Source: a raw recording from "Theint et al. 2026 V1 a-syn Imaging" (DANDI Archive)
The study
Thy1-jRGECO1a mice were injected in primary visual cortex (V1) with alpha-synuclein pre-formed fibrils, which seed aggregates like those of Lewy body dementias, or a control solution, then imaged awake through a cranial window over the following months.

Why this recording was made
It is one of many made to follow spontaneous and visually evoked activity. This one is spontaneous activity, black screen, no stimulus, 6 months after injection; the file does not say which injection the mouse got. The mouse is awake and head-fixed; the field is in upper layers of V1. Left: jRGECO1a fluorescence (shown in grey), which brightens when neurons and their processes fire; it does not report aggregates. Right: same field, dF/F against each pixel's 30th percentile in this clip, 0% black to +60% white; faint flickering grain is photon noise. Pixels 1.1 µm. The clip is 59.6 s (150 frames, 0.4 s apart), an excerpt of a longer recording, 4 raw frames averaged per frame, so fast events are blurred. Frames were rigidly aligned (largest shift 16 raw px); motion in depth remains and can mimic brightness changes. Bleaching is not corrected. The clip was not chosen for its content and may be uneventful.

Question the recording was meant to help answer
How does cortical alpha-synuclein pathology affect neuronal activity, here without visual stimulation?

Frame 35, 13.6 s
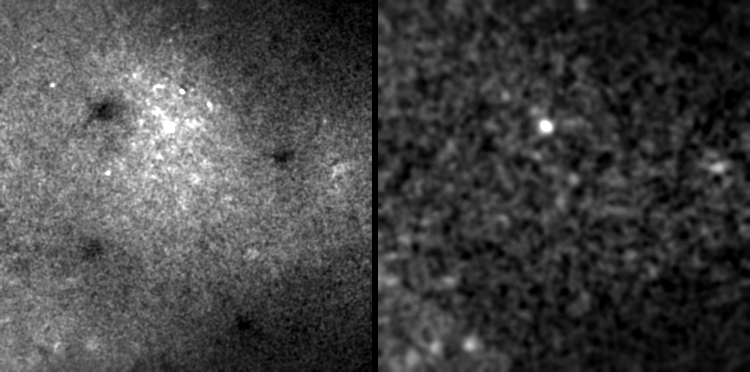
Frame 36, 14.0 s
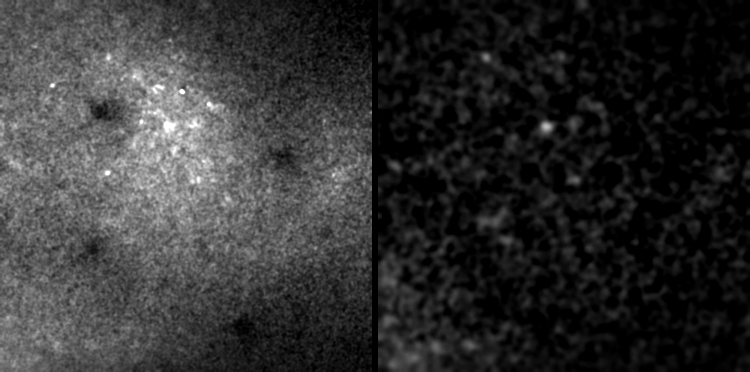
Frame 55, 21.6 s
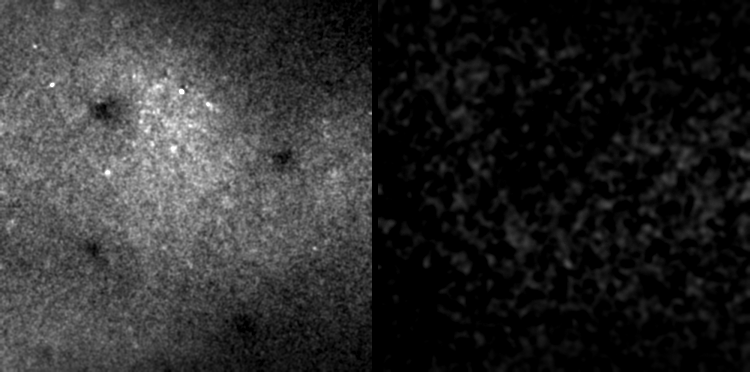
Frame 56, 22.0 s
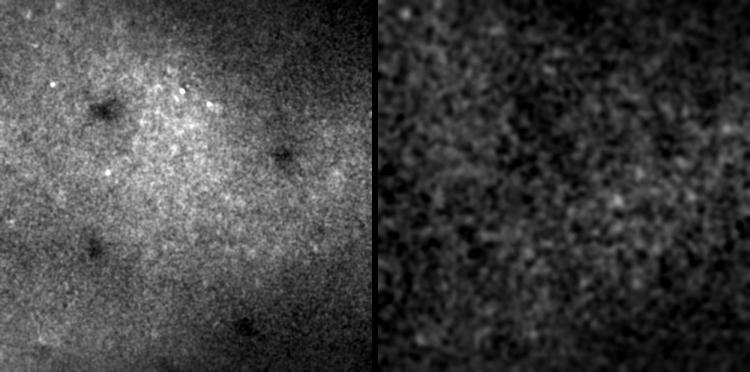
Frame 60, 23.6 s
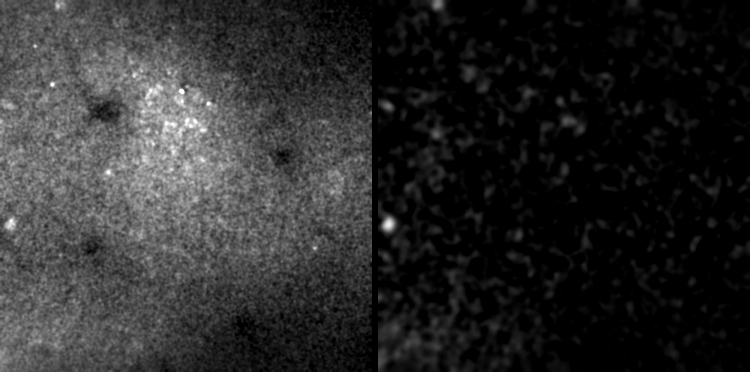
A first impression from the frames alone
Lower-left neuropil is repeatedly the last region to lose signal after a field-wide rise. Frames: lower-left neuropil stays raised while most of the field falls at 14.0, 23.6, 27.6, 31.2, 36.8-37.2 and 59.6 s. During the rise of 32.0-34.0 s it also peaks last. It is not spared at 45.6 or 52.4 s. Inference: one patch of axons and dendrites could receive longer-lasting input, have slower calcium clearance, or lie at the trailing end of a slow activity gradient crossing V1. Alternatives are slight tissue tilt, a vessel above the corner changing its absorption, or residual displacement. Straight-looking patch borders in some frames may be compression blocks. The repeated lag makes this more than a single local event.

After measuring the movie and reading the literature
A corner of visual cortex that quiets late
In one mouse, one patch of visual cortex brightens together with its surroundings but stays bright about half a second to a second longer, both in darkness and while the mouse watches moving stripes; what makes that patch slower, and whether it is nerve activity at all, was not tested.

What is not known comes first. No depth stack, calcium-insensitive channel, area map or treatment label exists for this mouse, so the cause is untested. What follows is a finding about one patch in one field, seen in two one-minute clips.

The upper layers of this visual cortex brighten and dim almost as a sheet. The first reader saw that the lower-left corner fades late, and it does: at the named falls it stays 6-10% of baseline above the field mean, and it peaks two frames late at 34.0 s. Over all falls it drops proportionally less in 21 of 24, and in 23 of 27 in the grating clip of the same field; the centre does so in 13 of 24 and 17 of 27.

It is not a delayed copy. The corner starts with its neighbours (peak lag 0.05 s), responds about 1.3 times as strongly, then keeps about a quarter of that response at 0.4 s, fading over the next second. It is the slowest of 25 tiles in both clips, with or without their strongest epochs.

This clip alone is only modestly significant (p 0.026-0.053). Replication carries the claim: same place, map correlation 0.89, and a kernel learned in either clip predicts the other while a reversed one does not. Peak-by-peak evidence is weaker, 14 of 18 with p=0.09 in the grating clip. The corner is the extreme of a reproducible map rather than a unique spot. Four other fields show no significant lag there; the 4-month field is different tissue.

Movement is weakened, not excluded. In this clip it explains about 1% of the excess, and the tail survives motion regression and restriction to still frames. Yet these two clips have the largest shifts, and in the grating clip the corner's structure changes with its brightness more than chance allows. Vessel absorption stays open: texture scales with brightness here, and my test of whether texture carries the tail was uninformative.

Processing is unlikely to have made it. The tail outlasts 0.4 s averaging and the 0.1 s raster; I used fluorescence, not the clipped dF/F panel. Rigid alignment leaves residual and depth motion. The edge-fill check passed its control only in this clip. The excerpts are one minute, so persistence is unknown.

I infer different tissue in the plane: the corner looks fibrous with few somata. Nearest known is shared V1 neuropil with gentle distance decay; timescales also lengthen beyond V1. Nothing links this to alpha-synuclein; seeded S1 neurons had normal decay. The source paper could not be read.

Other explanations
1. Motion in depth with tilt, about 15%. For: largest rigid shifts in exactly these two clips (16 px; others 2-10). In 087 LL structure differs between high and low frames (0.80 vs 0.90 random splits and 0.87 [0.83,0.91] circular-shift null), vessels show displacement doublets, and x-shift correlates with the field signal (-0.43). Against: in main, shifts, focus and vessel contrast explain 1% of the LL excess and structure is unchanged (0.90 vs 0.90); tail survives motion regression in both and low-motion frames. Smooth defocus not excluded.
2. Haemodynamic occlusion or vessel absorption, about 20%. For: spatially heterogeneous in GFP imaging (PMC12119086); in main LL texture scales with brightness (slope 1.07), as transmission change or active fibres would give; template match also rises with LL excess (+0.40). A test of whether texture carries the tail was uninformative (0.37 and 1.14, null CI about +/-1.1 to 1.3). Against: slope 0.33 (CI -0.28 to 1.13) in 087; residuals of 10-15% versus about 1% at locomotion onset in that paper; tail begins at 0.4 s.
3. Travelling gradient, about 5%: peak lag 0.05 s; waves faster than 0.4 s are not testable.
4. Processing, under 3%: see full report. Edge-fill control detected in main, missed in 087, so the edge test counts only for main.
5. Chance or one strong epoch, under 3%: persists without it in both.

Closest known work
Nearest: PMC5519560 (opened): V1 L2/3 neuropil, coherent over the field, correlation falling about 11-12% over 200 µm. Same: largely shared neuropil signal with distance dependence. Differs: zero-lag correlations; no local offset-kinetics map in the passages read. Left as new: a fixed slow patch of 100-160 µm within one field, reproducible with and without stimulus.
PMC11373856 (opened): spike timescales lengthen from V1 to higher areas, similar in spontaneous and stimulated conditions; between areas, spikes.
PMC12119086 (opened): haemodynamic occlusion varies with depth and area; main rival.
PMC7318612 (opened): z-motion mimics synaptic signals; rival.
PMC8643497 (opened): fibril-seeded S1, single-cell decay unchanged; its discussion cites slower decay in a Thy1 alpha-synuclein transgenic.
PMC11905346 (search abstract only): longer population timescale in association than sensory cortex.

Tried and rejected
Simple delay (peak lag 0.05 s). Focus, vessel darkness, integer shifts (1% in main). Sub-pixel and structural components (tail remains). Static nonlinearity (would be time-symmetric; anticausal tail adds nothing). One strong epoch. Uniqueness: LL is the extreme, not the only deviant. In main the upper right leads (-0.20, CI -0.39 to -0.07) and the lower right trails after motion regression (0.27, CI 0.13-0.51; not in 087); the upper left shows weaker steps of the same sign in both clips (16/24 and 18/27, p about 0.03). Generic corner effect: leading domains in the other 4 fields have no significant asymmetry (p 0.10-0.83); one of 20 region tests there has a CI above zero (050 upper left). No search was left for alpha-synuclein calcium buffering.

